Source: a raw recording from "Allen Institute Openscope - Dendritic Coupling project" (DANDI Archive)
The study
The collection was made to test predictive coding ideas, by asking whether coupling between distal apical dendrites and cell bodies of pyramidal neurons depends on how well visual input matches predictions. Mice were habituated to Gabor-patch sequences and natural movies, whose patterns were violated in later sessions.

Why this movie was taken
It is one excerpt of many recordings, not chosen for what it shows. An awake head-fixed female mouse (621603, Rbp4-Cre;Camk2a-tTA;Ai93, 168 days old), free to run, views Gabor sequences throughout ('rotate' block: four 0.3 s images then 0.3 s blank, every 1.5 s). Surprise sequences: 7.9-12.1 s and 24.4-27.1 s. Mean running speed is about 1 cm/s at 4.4-8.8 s, otherwise 0. Two-photon GCaMP6f in layer 5 pyramidal neurons of area AM; brightening reports calcium rises. Left: nominal 20 µm, aimed at apical dendrites. Right: nominal 300 µm, aimed at cell bodies. Planes are simultaneous; a bright cell can ghost at the same spot in the other panel. Clip 0-44.41 s, 160 frames, each averaging 3 raw frames (10.7 Hz), about 0.28 s apart. Motion-corrected and denoised by the authors; fixed contrast set separately per panel, gamma 0.7. Scale not recorded; the view may be rotated or mirrored.

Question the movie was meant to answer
Does calcium signal change in either plane, where and when, and does any change relate to the other plane, the surprise sequences or running?

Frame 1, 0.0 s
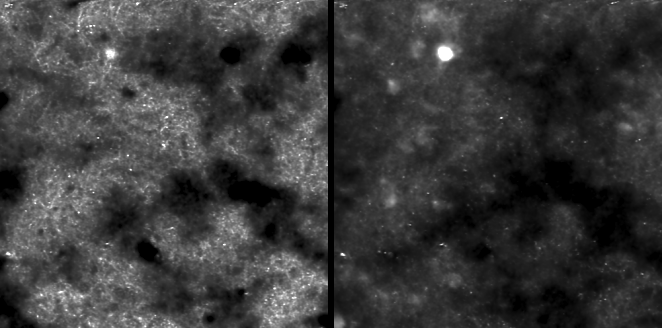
Layer 5 pyramidal neurons of visual area AM are being read at two depths while the awake mouse, not running, watches Gabor sequences. Each cell body sends an apical dendrite toward the surface, where it branches into a tuft. In other work, somata are driven largely by basal and perisomatic inputs while tufts receive much feedback; back-propagating spikes and dendritic calcium spikes couple the two. The experiment asks whether that coupling shifts when a sequence breaks prediction. GCaMP6f reports calcium, so it follows spiking indirectly and decays over hundreds of milliseconds.

At the start, the shallow plane holds a dense mesh of fine, speckled labelled processes, probably tuft branches with some axons, interrupted by dark gaps that are probably blood vessels and their shadows. In the deep plane, one soma far outshines its surroundings, with a faint process leaving it; a few other cell-sized patches are dim, as expected if most labelled neurons are quiet or out of focus. The small bright spot at the matching place in the shallow plane is probably this soma's ghost, not its dendrite. One frame cannot tell whether that soma is firing or simply has high resting fluorescence from strong expression or poor health; its change over time will help.

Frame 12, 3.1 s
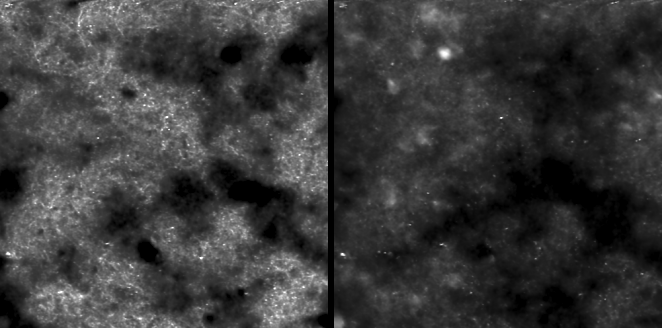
The bright layer 5 soma is recovering from a large calcium rise that began before the clip, but not smoothly. Its saturated disc shrinks to 1.1 s, swells again at 1.4-1.7 s, then shrinks steadily, so a second, smaller burst probably interrupted the recovery. By 3.1 s it is much dimmer, though still the brightest cell in the deep plane. That largely settles the earlier doubt: much of its brightness was activity, not just fixed high expression. From the second flare the signal takes about 2 s to fall toward rest, longer than GCaMP6f takes after a few spikes, so a strong burst is being cleared by pumps and buffers, or the cell kept spiking at a falling rate; display saturation hides the early time course.

The matching shallow spot follows both the fall and the second flare and is almost gone, supporting a ghost rather than dendritic coupling. The rest of the tuft mesh shows no clear change. A small patch at the deep plane's far edge is brighter at 3.1 s, but needs later frames. The mouse is still, before any surprise sequence, so neither explains these bursts.

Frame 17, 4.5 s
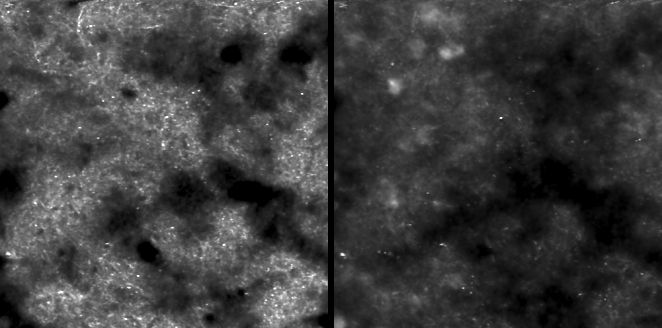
Calcium activity in the layer 5 plane is passing between individual cells rather than rising across the population. The patch at the deep plane's far edge proves to be a real, brief transient: it peaks at 3.4 s and is nearly gone by 3.9 s. That fits GCaMP6f decay after a short burst, unlike the first soma's long decline, which continues. As that soma dims, a cell touching it brightens slightly by 4.5 s, giving a two-lobed shape. A separate soma nearby, dim before, begins to rise at about 4.2 s and is clearly brighter at 4.5 s, so it has probably just begun firing.

That rise falls close to the start of the running bout, but speed is known only as 2.2 s averages (first above zero at 4.4-6.6 s), so which came first cannot be told. Locomotion and arousal alter cortical firing in other work, but one cell near one bout could be chance.

In the shallow plane, a curved process and a short segment near one edge drift up slightly from about 3.6 s and rise clearly at 4.5 s, in step with the newly active soma. They may be tuft dendrites or axons; shared timing is the only tie to that soma so far. No surprise sequence has occurred yet.

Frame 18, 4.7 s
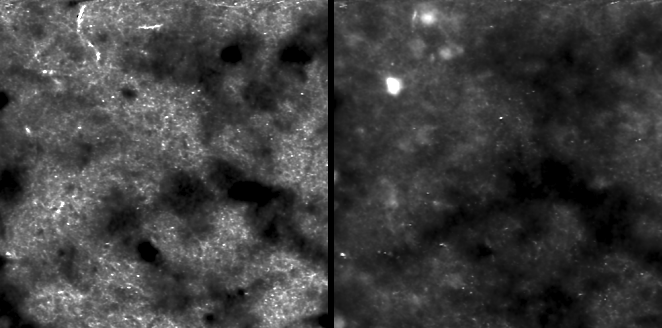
Two layer 5 neurons and several superficial processes become strongly active together, near the start of the running bout. The soma that began rising at 4.5 s now saturates the display, as expected from a burst of spikes, and a second soma near the field edge jumps from rest. The first active soma and its neighbour keep dimming, so even now only a few cells are recruited.

In the shallow plane, the curved process and a short segment near it brighten sharply along their visible lengths, and smaller fragments farther away join them. If they are tuft dendrites, a back-propagating burst or a dendritic calcium spike could do this; an active axon is also possible. The thin line beside the second soma and two small spots in the deep plane match active shallow structures in position, so they are probably ghosts.

The curved process and short segment rose with the first of these two somata at 4.5 s, before the second soma moved, which favours that cell as a partner. Shared arousal or movement drive remains possible: the running record is too coarse to order movement and calcium, and no branch can be traced to a soma. Surprise cannot explain it, since no sequence has been violated yet.

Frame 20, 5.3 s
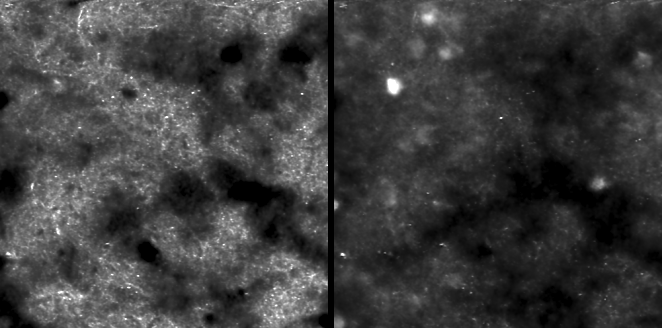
Layer 5 recruitment continues into the running bout, but one cell at a time. A third soma, beside a dark, probably vascular gap, appears at 5.0 s and stays bright. A fourth, near the far edge, rises modestly by 5.3 s. The second soma peaks at 5.0 s and is already falling, as after a short burst. The strongest soma remains saturated, from continued spiking or calcium not yet cleared. These staggered onsets could reflect an arousal or movement signal acting on cells with different thresholds, or ongoing spontaneous or visual activity.

In the shallow plane, the short segment fades first, then the curved process drops sharply by 5.3 s, while a few thin fragments elsewhere brighten slightly. Their transient therefore outlasts neither the second soma's nor the strongest soma's. Thin processes often clear calcium faster than somata, so the mismatch alone does not exclude coupling. Their deep-plane counterparts fade too, supporting ghosts. The spot matching the saturated soma is probably also a ghost. No surprise has occurred yet.

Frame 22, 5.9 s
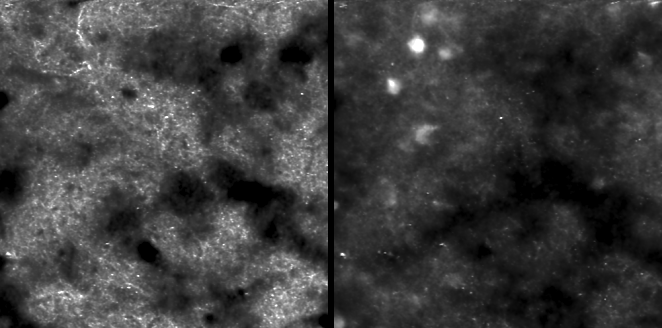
Layer 5 activity is handed to a new set of cells rather than building up as running continues. A soma lying between the strongest and second somata, dim at 5.3 s, rises at 5.6 s and saturates by 5.9 s, as expected from a burst. Deeper in the field, an irregular patch with a pointed extension brightens mainly by 5.9 s, probably a cell partly in focus. Meanwhile the strongest and second somata fade, and the third nearly disappears. A locomotion signal, if involved, is therefore not holding these cells equally active.

In the shallow plane, a different set of segments lights at 5.6-5.9 s: two short pieces near the position matching the newly active soma, one of them running alongside the middle of the curved process, and a thin beaded line farther off. The ends of the curved process that flared at 4.7 s stay dim, so this is probably another dendrite or axon crossing it, not the same one firing again. A ghost could add light close to the soma, but a round soma cannot explain elongated pieces or the distant line. They rise in the same frames as the soma, so they are candidate branches of its tuft, separate from the group that lit at 4.7 s. Surprise still cannot contribute.

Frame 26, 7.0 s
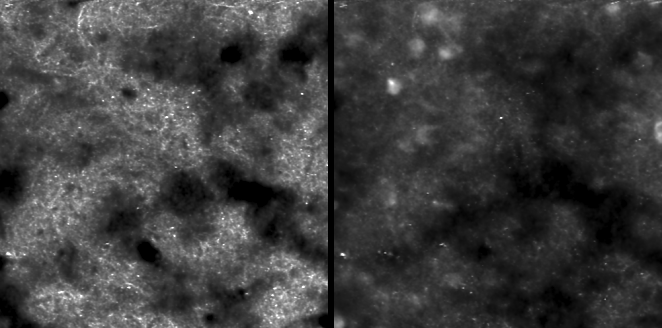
Layer 5 activity moves on again while running continues. The soma that saturated at 5.9 s dims quickly from 6.1 s to a faint round patch by 7.0 s, and the irregular cell mostly fades by 6.4 s, both as expected when a short burst ends and calcium is cleared. A brighter soma nearby, the one that saturated at 4.7 s, fades only slowly, suggesting a large calcium load or some continued spiking. Meanwhile, a soma at the upper field edge rises by 6.1 s, peaks around 6.4 s and falls; a cell cut off by the field corner is bright at 5.9-6.1 s. A different cell, partly cut off at the side edge, lights up from 6.7 s; its dark centre is probably a nucleus excluding GCaMP6f.

In the shallow plane, the segments that lit with the 5.9 s soma are nearly back to rest by 6.1-6.4 s, sooner than the soma itself. A separate thin process brightens at 6.1-6.4 s, together with the upper-edge soma but laterally offset from it, so it is not its ghost. A branch of that cell's tuft is possible; the corner cell's tuft, an unrelated dendrite or an axon is too. Running continues, and no surprise has occurred yet.

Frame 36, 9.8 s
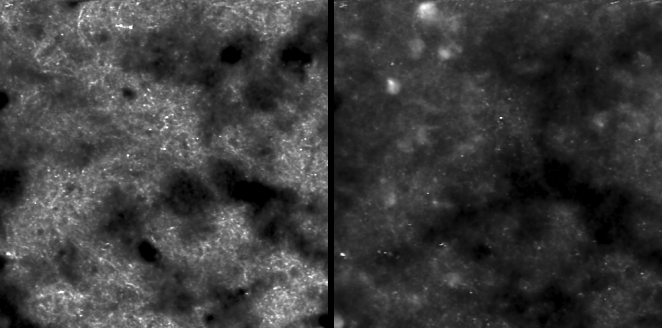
A layer 5 soma fires for a second time and the same shallow processes light with it again, the strongest sign of soma-tuft coupling so far. The soma that saturated at 4.7 s flares at 8.7-8.9 s and is mostly down by 9.5 s. In those same two frames the curved process brightens at both ends and the short segment near it brightens too, just as at 4.7 s, then all drop by 9.2 s. Repetition of the same shape makes chance overlap unlikely and fits a back-propagating burst or a dendritic calcium spike in one neuron, though no trunk is traced. Fragments that lit at 4.7 s but stay dark now probably belong to another cell, such as the second soma, which is silent.

Earlier, a new soma brightens by 7.5 s, peaks near 7.8 s and has almost faded by 8.4 s. Several shallow segments near its matching position, and others far across the field, rise with it; they are elongated and offset, so not its ghost, but one co-activation cannot separate tuft from axons.

The 7.5 s onset precedes the 7.9 s surprise, which cannot have triggered it. The 8.7 s flare falls within the surprise and about where running ends, so its cause is open. By 9.8 s an upper-edge soma and a short shallow segment beside it are active. Neither plane shows a population-wide response.

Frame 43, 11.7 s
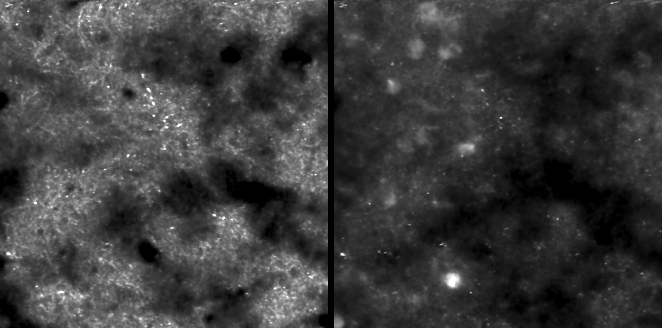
With the mouse still, layer 5 neurons keep firing in brief, separate bursts, so running is not needed for this pattern. The upper-edge soma peaks at 10.1 s and fades by 10.3 s together with the short shallow segment beside its matching position, which adds one possible soma-tuft pair. An unbranched shallow process then lights along its length at 10.1-10.3 s and is gone by 10.6 s, with no soma rising in the deep plane. It could be a local dendritic event, a tuft branch of a cell outside the plane, or an axon.

That process lies near the position of a soma that stays dim then, but rises slightly at 11.5 s and saturates at 11.7 s, when the process is silent. This argues against simple coupling between them. An elongated deep cell also brightens from 11.5 s, while a beaded chain of shallow spots strengthens from 11.2 s onward, perhaps spines or boutons; their link to that cell is unproven. All this falls within the surprise period, but staggered onsets show no common response.

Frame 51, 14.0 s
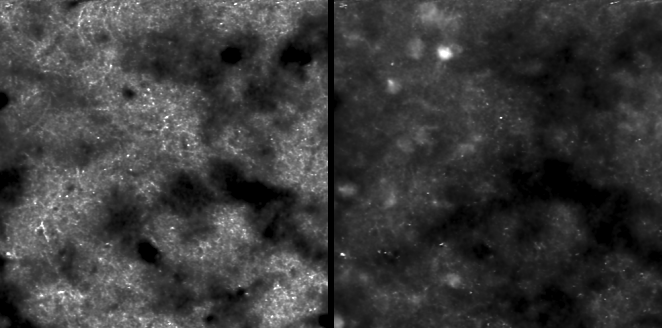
Layer 5 neurons keep firing in separate bursts after the surprise sequences end at 12.1 s, so violated input is not needed to sustain this pattern. The soma that saturated at 11.7 s is still bright at 12.0 s but has largely decayed by 12.6 s, as expected once a burst stops. The elongated cell dims by 12.0 s, then brightens again at 12.8-13.1 s before fading, a probable second burst. The beaded shallow chain mostly fades by 12.0 s and does not return with that second burst, which weakens their possible link.

One of two adjacent somata, modestly raised from 12.6 s, saturates at 14.0 s. A cell at the field's side edge and a small forked shallow process also appear at 14.0 s. The process is offset from the edge cell and has a branched shape, so it is not a simple ghost. It could belong to that cell's tuft, but one shared onset cannot establish coupling. The mouse remains still.

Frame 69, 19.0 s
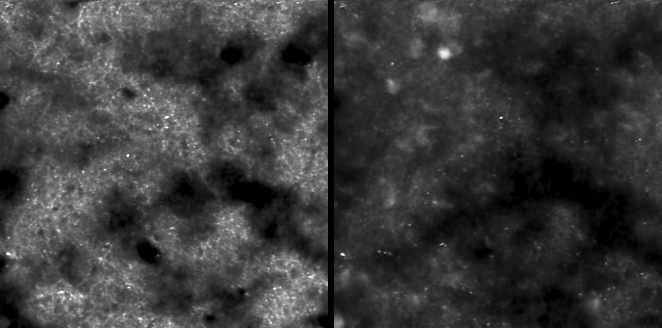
Layer 5 activity narrows to a few cells while the mouse stays still and sees expected sequences. At 14.8 s several cells are active together: the saturated soma, the side-edge cell, and two small patches that are gone by 15.6 s, consistent with short bursts. The saturated soma shrinks slightly at 15.6 s, flares again at 16.2-16.5 s, then declines through 19.0 s, so it probably fired a second burst before its calcium was cleared. Only a far-edge soma brightens later, from 18.4 s, so repeated visual input alone does not keep most cells strongly active.

In the shallow plane, the forked process and the side-edge cell rise, dip and rise again together, peaking at 14.2 and 14.8 s, and both are fading by 15.1 s. A shared double peak strengthens soma-tuft coupling, although an axon with the same drive remains possible. The round shallow spot brightening with the saturated soma matches it in place and timing, so it is probably a ghost.

At 16.2-16.5 s, however, thin segments on either side of that ghost brighten briefly, then vanish by 16.8 s. They did not brighten when the ghost was as strong at 14.5 s, so they are not its halo. They may be tuft branches invaded by the second flare but not detectably by the first.

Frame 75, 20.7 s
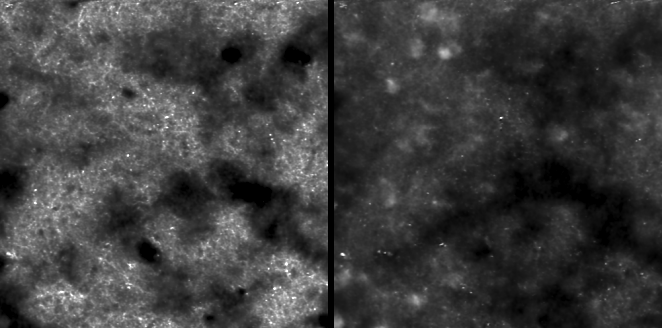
The one soma that dominated the layer 5 plane keeps clearing calcium, and at the end of the interval weak activity begins elsewhere. Its signal falls steadily from 19.0 to 20.7 s with no new flare, as expected if bursting has stopped and pumps are lowering calcium. At 20.7 s two other cell-sized patches brighten, one near the field's far edge and one deep in the middle of the opposite side. Both are modest and diffuse, so they probably reflect a few spikes or cells partly out of focus.

In the shallow plane, bead-like spots in one corner brighten from 20.4 s and more strongly by 20.7 s, and a small row elsewhere also strengthens. They match neither deep patch in position, so they are not ghosts. Beads suggest axonal boutons or dendritic spines; the spots start slightly before the deep patches, but no link can be shown. The mouse is still and sees expected sequences, so neither running nor surprise explains this activity.

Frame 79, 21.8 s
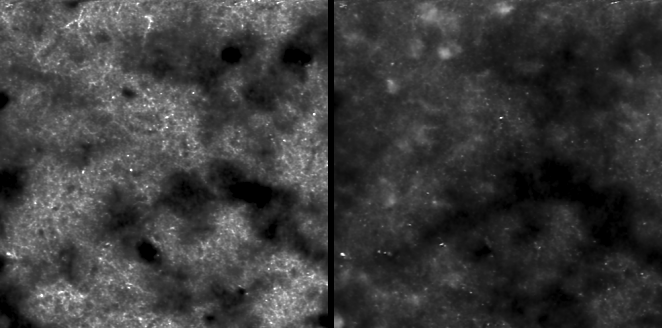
Layer 5 activity stays sparse and brief, then ends in a new candidate soma-tuft pairing. The two patches that appeared at 20.7 s dim at 20.9 s and are essentially gone by 21.2 s, while the corner beads also fade quickly, consistent with a few spikes followed by calcium clearance. The formerly dominant soma keeps dimming without another burst.

In the shallow plane, a thin oblique process lights along its length at 21.2 s and mostly fades by 21.5 s, with no deep soma rising. It is the same process that lit at 10.1-10.3 s, again alone. Its repeated independence suggests a dendrite of a neuron outside the deep plane, an axon, or a branch with its own local events.

At 21.8 s an upper-edge soma rises together with a short hooked shallow segment and a branched process farther away. Their shapes and offsets argue against ghosts. This soma lies well to the side of the upper-edge soma active at 10.1 s, and the hooked segment is not the one that lit then, so this is a second pair rather than a repeat. One co-activation leaves shared drive or axons possible. The mouse is still and no surprise is present, so such co-activity requires neither.

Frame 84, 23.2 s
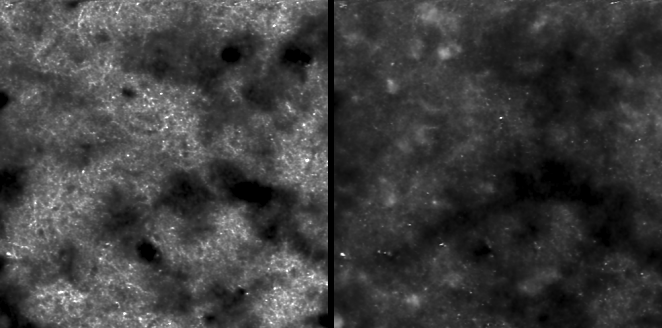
The new candidate soma-tuft pair completes a brief shared transient, then layer 5 falls nearly quiet before other cells begin to rise. The upper-edge soma peaks at 22.1 s and is mostly dark by 22.3 s. The hooked shallow segment and the branched process stay bright at 22.1 s and drop sharply by 22.3 s, with only a weak remnant of the branched one. Matched rise and fall is what a back-propagating burst or a dendritic calcium spike in one neuron would produce; shared drive to a separate dendrite or axon remains possible, because no trunk is traced.

From 22.9 s an elongated deep patch, probably a cell or two adjacent cells slightly out of focus, starts to brighten and is clearer by 23.2 s, when small patches elsewhere in the deep field also rise. Scattered shallow fragments brighten at the same time, including a short process near the upper edge and a compact spot near the side edge. With several cells and several fragments starting together, no fragment can be assigned to a soma. The mouse is still, and the next surprise begins only at 24.4 s, so neither explains these onsets.

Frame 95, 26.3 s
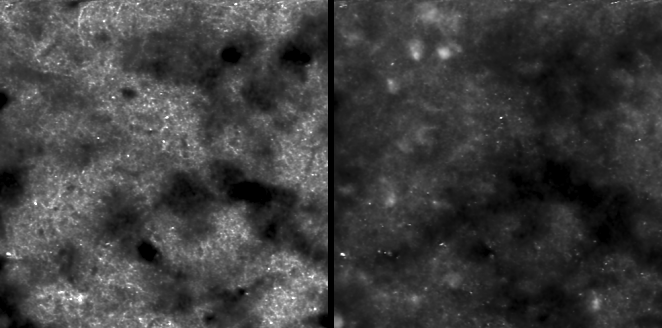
The repeatedly dominant layer 5 soma fires what is probably a burst just before the second surprise sequence, and others follow individually. Its signal creeps up from about 23.2 s, jumps at 24.0 s and peaks at 24.3 s, then dims through 24.6 and 25.1 s toward its raised baseline, as expected when spiking stops and calcium is cleared. The jump precedes the 24.4 s start, so the violated image did not trigger it.

During the sequence, part of the soma next to it brightens by 25.7 s and stays raised at 26.3 s. The side-edge cell that was active at 14 s rises weakly at 25.4-25.7 s and fades, and the far-edge soma brightens strongly at 26.3 s. Surprise could contribute to these, but similar staggered activity occurs without it.

At 24.0-24.3 s a thin shallow segment beside the dominant soma's matching position brightens, one of the pair that lit at 16.2 s, while the ghost itself is weak, so a tuft branch may again have been invaded. The forked process that followed the side-edge cell at 14 s stays silent during its weaker event at 25.7 s. In other layer 5 neurons smaller somatic transients are the ones most often lost before the tuft (PMC6974354), which would fit.

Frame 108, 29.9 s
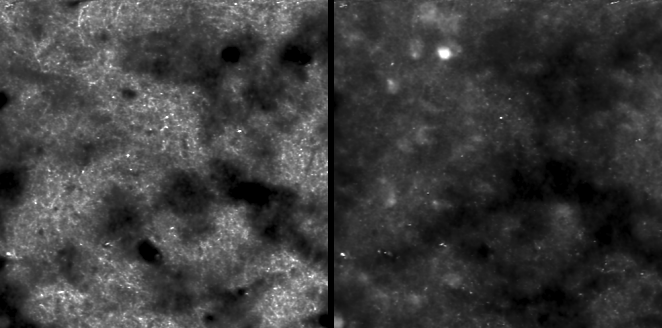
Only single cells are active as the surprise sequence ends, and then the dominant soma fires again. The neighbouring soma and the far-edge cell are already dimming at 26.8 s and continue to fade, as expected when short bursts end and calcium is cleared. Neither stays fully active until the surprise ends at 27.1 s, so the violated input does not hold them up. An upper-edge cell then gives a brief transient, rising at 27.4 s, peaking at 27.7 s and nearly gone by 28.2 s, after expected sequences have resumed.

The cell that peaked at 24.3 s, back at its raised baseline at 28.2 s, brightens gradually from 28.8 s and nearly saturates by 29.6-29.9 s, so spiking probably built up over about a second. This begins nearly 2 s after expected sequences resumed, with the mouse still, so its repeated bursts look intrinsic to the cell or driven by its ongoing inputs rather than tied to surprise or running.

The shallow segments that flickered beside its position with the abrupt 24.0 s burst stay flat during this slow rise. Somatic calcium can therefore climb without a detectable tuft partner; a gradual build-up may involve spiking too slow or weak to invade the tuft.

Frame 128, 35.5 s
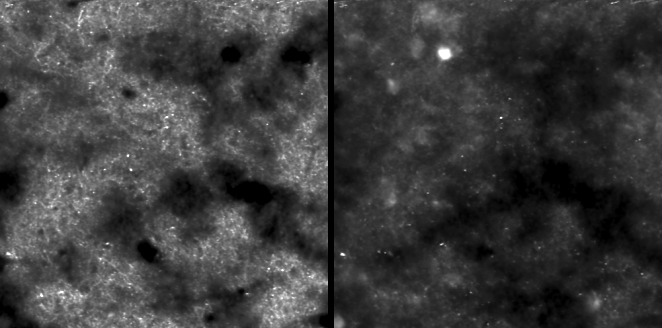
A second soma joins with a set of shallow processes that light with it twice, giving another repeated soma-tuft candidate. A soma beside the dark, probably vascular band rises weakly at 30.2 s, then strongly at 31.3-31.6 s, and has faded by 32.1-32.7 s. Several thin shallow segments spread around and beyond its matching position brighten at 30.2 s, dim, and brighten again at 31.3-31.6 s. The same shapes returning with the same soma are hard to explain as ghosts or chance, and fit one tuft invaded by both events; untraced trunks leave axons with shared drive possible.

The dominant soma meanwhile goes through another full cycle: brightest at 30.4-31.0 s, falling through 31.8 and 32.7 s, near its baseline at 33.5-34.4 s, then jumping at 34.9 s to a peak at 35.2 s. The 2-3 s decline is longer than GCaMP6f needs after a few spikes, so a large calcium load or tapering spiking probably prolongs it. Its flanking shallow segments stay flat during the 30 s burst but flicker weakly at 35.2 s. The far-edge soma also brightens at 35.2-35.5 s, and another deep patch does so at 33.0 s.

All this happens without running or surprise, which favours intrinsic excitability or ongoing input, though the repeating images could contribute.

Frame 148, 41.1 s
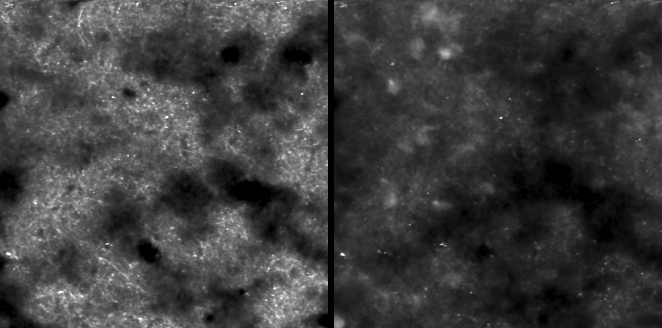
Cells that fired during the running bout fire again while the mouse is still, one with the same shallow partners. The soma that saturated at 5.9 s gives a brief burst at 35.8-36.3 s, and the same two short segments and distant beaded line that accompanied it then brighten again at 36.0 s. Repetition of this pattern makes a shared neuron likely, though no trunk is traced. Three more cells from the running bout follow: the soma beside the dark vascular gap (active at 5.0 s) at 39.1 s, the far-edge soma at 39.4 s and the upper-edge soma (6.4 s) at 39.7 s, the last with a weak flicker of its earlier thin process. Running is therefore not required for any of them.

The dominant soma falls quickly by 36.3 s, then more slowly to its raised baseline by 39.1 s, repeating its earlier recoveries. As its glare fades, the dimmer neighbour shows again as a ring, probably GCaMP6f in cytoplasm around a nucleus.

The oblique shallow process seen at 10.1 and 21.2 s lights again at 38.5 s. Weak deep activity elsewhere in that frame is not at its position, so it still has no identified soma. Sequences are expected throughout.

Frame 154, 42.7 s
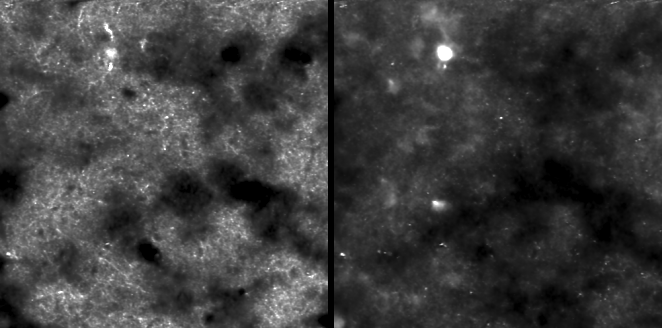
Two layer 5 somata fire probable bursts in succession, and each has shallow processes that follow it. A soma near the end of the dark, probably vascular band rises faintly at 41.9 s, is bright at 42.2-42.5 s and dims by 42.7 s. A thin shallow segment near its matching position and a small forked one farther away follow the same course.

The dominant soma then rises by 42.5 s and saturates by 42.7 s, with its largest bright area of the clip. Elongated shallow segments on either side of its matching position light strongly at 42.5-42.7 s, joined by another short one to the side at 42.7 s. The round spot between them is probably the soma's ghost, and the small deep spot beside the soma a ghost of one segment. The two flanking segments are the ones that flickered at 16.2, 24.0 and 35.2 s, so this looks like the same tuft invaded more fully. In other layer 5 neurons larger somatic events reach the tuft more reliably (PMC6974354); untraced trunks still leave axons or shared drive possible.

Separately, the recurrent oblique shallow process lights at 41.6-41.9 s, before either soma is bright, its fourth clear event without a soma at its position. Neither running nor surprise is present.

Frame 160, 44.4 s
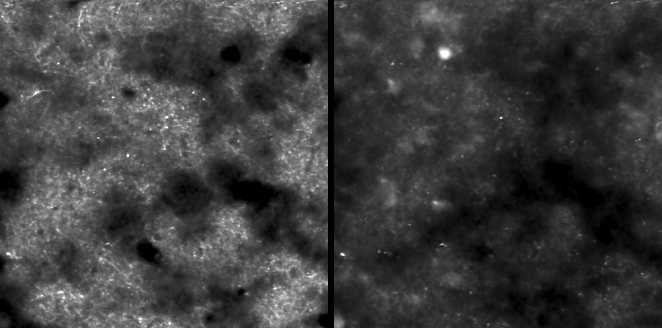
The dominant layer 5 soma stops bursting and begins its usual slow recovery, while its candidate tuft segments clear much faster. The elongated shallow segments dim by 43.0 s and are nearly gone by 43.3 s, whereas the soma is still saturated at 43.6 s and has only partly dimmed and shrunk by 44.4 s. Thin branches have more membrane per volume, so calcium clears sooner; weaker or briefer dendritic entry is also possible. The round shallow spot instead fades with the soma, supporting a ghost. The soma near the probable vessel keeps dimming.

A ring-shaped cell at the side edge, its nucleus probably excluding GCaMP6f, rises at 43.0 s, peaks at 43.3-43.6 s and has largely faded by 44.4 s, a short burst; it is probably the edge cell seen at 7.0 s. A branched shallow process then lights at 44.1 s and is already fading by 44.4 s. The only deep cells rising just before it, at 43.9 s, are weak and far away, so it may be a local dendritic event, an axon or an out-of-plane cell's tuft. The mouse is still and no surprise is present; the clip ends with sparse, staggered activity.

